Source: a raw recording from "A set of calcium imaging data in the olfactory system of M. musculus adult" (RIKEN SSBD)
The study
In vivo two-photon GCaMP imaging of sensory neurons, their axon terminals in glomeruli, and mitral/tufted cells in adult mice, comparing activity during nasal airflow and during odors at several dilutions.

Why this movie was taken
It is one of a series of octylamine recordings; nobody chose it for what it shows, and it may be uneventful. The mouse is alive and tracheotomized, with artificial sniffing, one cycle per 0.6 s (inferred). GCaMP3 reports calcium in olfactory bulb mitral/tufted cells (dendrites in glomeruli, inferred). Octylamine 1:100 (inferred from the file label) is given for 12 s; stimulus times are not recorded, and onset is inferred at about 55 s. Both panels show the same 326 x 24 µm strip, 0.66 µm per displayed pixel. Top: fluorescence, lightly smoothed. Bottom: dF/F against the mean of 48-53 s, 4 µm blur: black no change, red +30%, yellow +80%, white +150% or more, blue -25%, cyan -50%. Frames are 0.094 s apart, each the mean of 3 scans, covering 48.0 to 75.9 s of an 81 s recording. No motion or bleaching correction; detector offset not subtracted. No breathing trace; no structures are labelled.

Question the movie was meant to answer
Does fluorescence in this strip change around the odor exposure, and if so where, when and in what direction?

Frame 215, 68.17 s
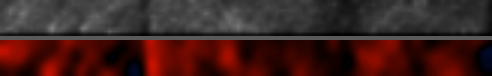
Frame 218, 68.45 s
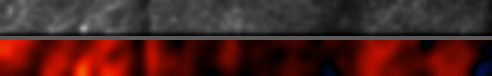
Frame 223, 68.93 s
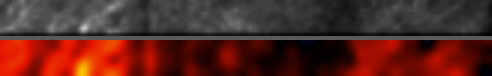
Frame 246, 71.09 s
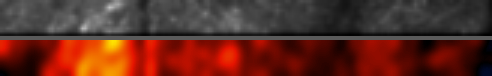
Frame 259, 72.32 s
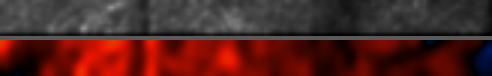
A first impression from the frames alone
A second, growing then fading train of sniff-timed calcium pulses after the odor response has nearly ended. Seen: the near tufts fall to about 6% above baseline at 68.17 s. They then pulse about every 0.6 s, at about 20% (68.45 s), 55% (69.1 s) and 75-80% (69.7-70.8 s), before fading to rest by about 75 s. Established: GCaMP3 decay or simple odor washout should only decline, and mitral/tufted off-responses are known. Inference: growth over about four sniffs after a near-silent second suggests gradual recovery of something the odor had disabled, such as adapted or depolarization-blocked sensory neurons, presynaptically inhibited terminals, or inhibited tufts. A falling odor tail passing back through the best-responding concentration is a specific alternative. The notes report the same return in two repeat recordings.

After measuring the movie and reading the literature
Odor response stops, then returns without new odor
In one group of nerve-cell branches in a mouse's olfactory bulb, the response to a smell nearly stops for about one sniff when the smell is (by inference) switched off, grows back over three or four sniffs and then fades; this happened in 4 of 4 recordings of the same spot, and whether leftover odor, the delivery system or the brain circuit causes it is untested.

First, the limits: no odor trace, blank trial, other dilution, sniff log or sensory-axon movie was available, so the cause is untested. All four recordings show one field, probably in one mouse.

Octylamine drives the leftmost area strongly; during the exposure its response declines to modest calcium pulses, one per artificial sniff. Around 67.2 s the suppressed middle glomerulus steps upward, a good sign that the odor stream ended (inference). In the near tufts the next pulse is missing, and fluorescence falls to 9% above rest at 68.17 s. Pulses then return on the sniff rhythm at about 28, 70, 97, 94 and 99%, fading to rest near 75 s.

The event is seen in 4 of 4 recordings. Three seconds after offset the signal is 0.81, 1.02, 0.75 and 1.00, against 0.32, 0.54, 0.15 and 0.62 from continued decay, with image shifts of at most 0.25 pixel. Averaging three scans, or showing a strip, could not create it, but the strip hides what neighbors do. The trough reaches near rest in two recordings only.

The returning activity occupies the same tufts as the last two seconds of odor (map correlation 0.83-0.94, 4 of 4) and roughly keeps the near tufts' pulse timing. It looks like an old drive coming back. But the far tufts do not share the missing sniff, and they shift their timing, in 4 of 4. 'The glomerulus falls silent' would therefore be too broad.

I prefer an ordinary cause, at about 45%: a sticky remainder of odor, first too weak for a desensitized pathway, then effective as sensitivity recovers, then gone. A toy model gives a dip and return in the post-odor period only with both ingredients. Against it, that model fails on the whole recording, the far tufts behave differently, and the odor-suppressed middle glomerulus is re-suppressed only slightly in 3 of 4 and not in 1. A circuit rebound, or a delivery transient with a fixed shape, remains open. Simple depolarization block, or a tail passing through a best concentration, fits less well because the first event is a loss, but the model against it fitted poorly.

The first reader's 'recovery of something the odor had disabled' is partly supported: re-growth is seen; recovery is inferred. Offset responses and adaptation in mitral/tufted cells are known. The nearest paper opened, PMC13066794, reports post-odor responses anticorrelated with the odor response; what is left is a gap and re-growth in the same tufts. The probable source paper was unreadable, and one close paper was unavailable. A photoionization trace plus axon imaging under the same valve sequence would decide.

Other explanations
1. Bulb circuit (25%): offset transiently inhibits near tufts or their terminals, which rebound. For: the middle glomerulus steps up as near tufts fall; near and far tufts behave differently in 4 of 4. Against: pulses near 1 need a sniff-locked drive, while the pre-odor sniff signal is only 0.01-0.02. Not tested: inhibition or axon input.

2. Delivery artefact (20%): second small puff, or valve/flow transient with a fixed envelope. For: near-identical timing in 4 of 4; no odor trace or blank. Against: no clear re-suppression of the middle glomerulus, no far-tuft dip, growth over three or four sniffs. Not excluded.

3. Depolarization block, or a falling tail passing back through a best concentration (5%). Simple forms predict a rise at offset; a toy bell-tuning model gave a spike and no dip, but that fit was poor with parameters at bounds, so weak evidence. The first event seen is a loss. Block with slow repriming remains possible and overlaps with the best explanation.

4. Other, including a brief change in sniff airflow at the switch (5%). Focus, in-plane motion, noise, bleaching and simple indicator decay are effectively excluded.

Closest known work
Nearest: PMC13066794 (opened at passages). GCaMP6f in mitral/tufted glomeruli of awake mice with PID-checked offsets; post-odor responses are anticorrelated with ON responses. Same: post-odor activity in mitral/tufted glomeruli. Left as new: a brief loss followed by sniff-by-sniff re-growth in the same excited tufts, in one glomerular area.

- PMC3578271 (opened at passages): OFF responses in 3% of responding juxtaglomerular cells and 2% of glomerular regions; passages read describe no gap and re-growth in an ON glomerulus.
- PMC8474650 (opened at passages): mitral/tufted adaptation; states substantial sensory-neuron recovery with a 6 s gap between pulses. Same: adaptation and recovery. Differs: tested with new odor pulses.
- PMC6397952 (opened at passages): some mitral/tufted cells respond to concentration decrements; no re-growing train in passages read.
- PMC3610170 (opened at passages): apparent offset responses can come from sniff bursts; here sniffing is artificial (inferred).
- PMC11908152 (opened at passages): non-monotonic concentration responses.
- PMC9352350 (opened at passages): delivery parts washed to minimize odorant adsorption, relevant to residual odor.
- PMC4219419, PMC5719977, PMC4672005 (opened at passages): nothing matching in passages read.
- PMC3761593 ('odor afterimage'): not in the open collection; could be close.

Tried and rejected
- Motion or focus: gap-to-train shift at most 0.25 px per axis in 4 of 4; no axial measure exists.
- Raw-data handling: each frame averages 3 scans (0.094 s), against a 0.6 s cycle and a 3 s re-growth; averaging and light smoothing can blur pulses but cannot create a repeated dip and return, and the fixed baseline does not change shape over time. The gray and dF/F panels agree. The 24 um strip and a 28 s excerpt hide neighboring tissue, so recruitment outside the strip is unknown. Single-plane imaging cannot separate overlapping cells.
- Repeated frames: none in main; 14 in FOV3_25, before the event.
- Indicator decay or smooth washout: observed is 1.6-5 times the extrapolation.
- Stopped sniffing: not supported.
- My earlier claims corrected: timing is conserved only in near tufts, the gap is not shared by far tufts, and far tufts peak earlier in 4 of 4 rather than 2.
- Baseline-to-train phase comparison dropped: 0.01 s period uncertainty accumulates over about 30 sniffs.
- Whole-trace models failed to reproduce the return.
- Whether near and far tufts belong to one glomerulus: unsettled.

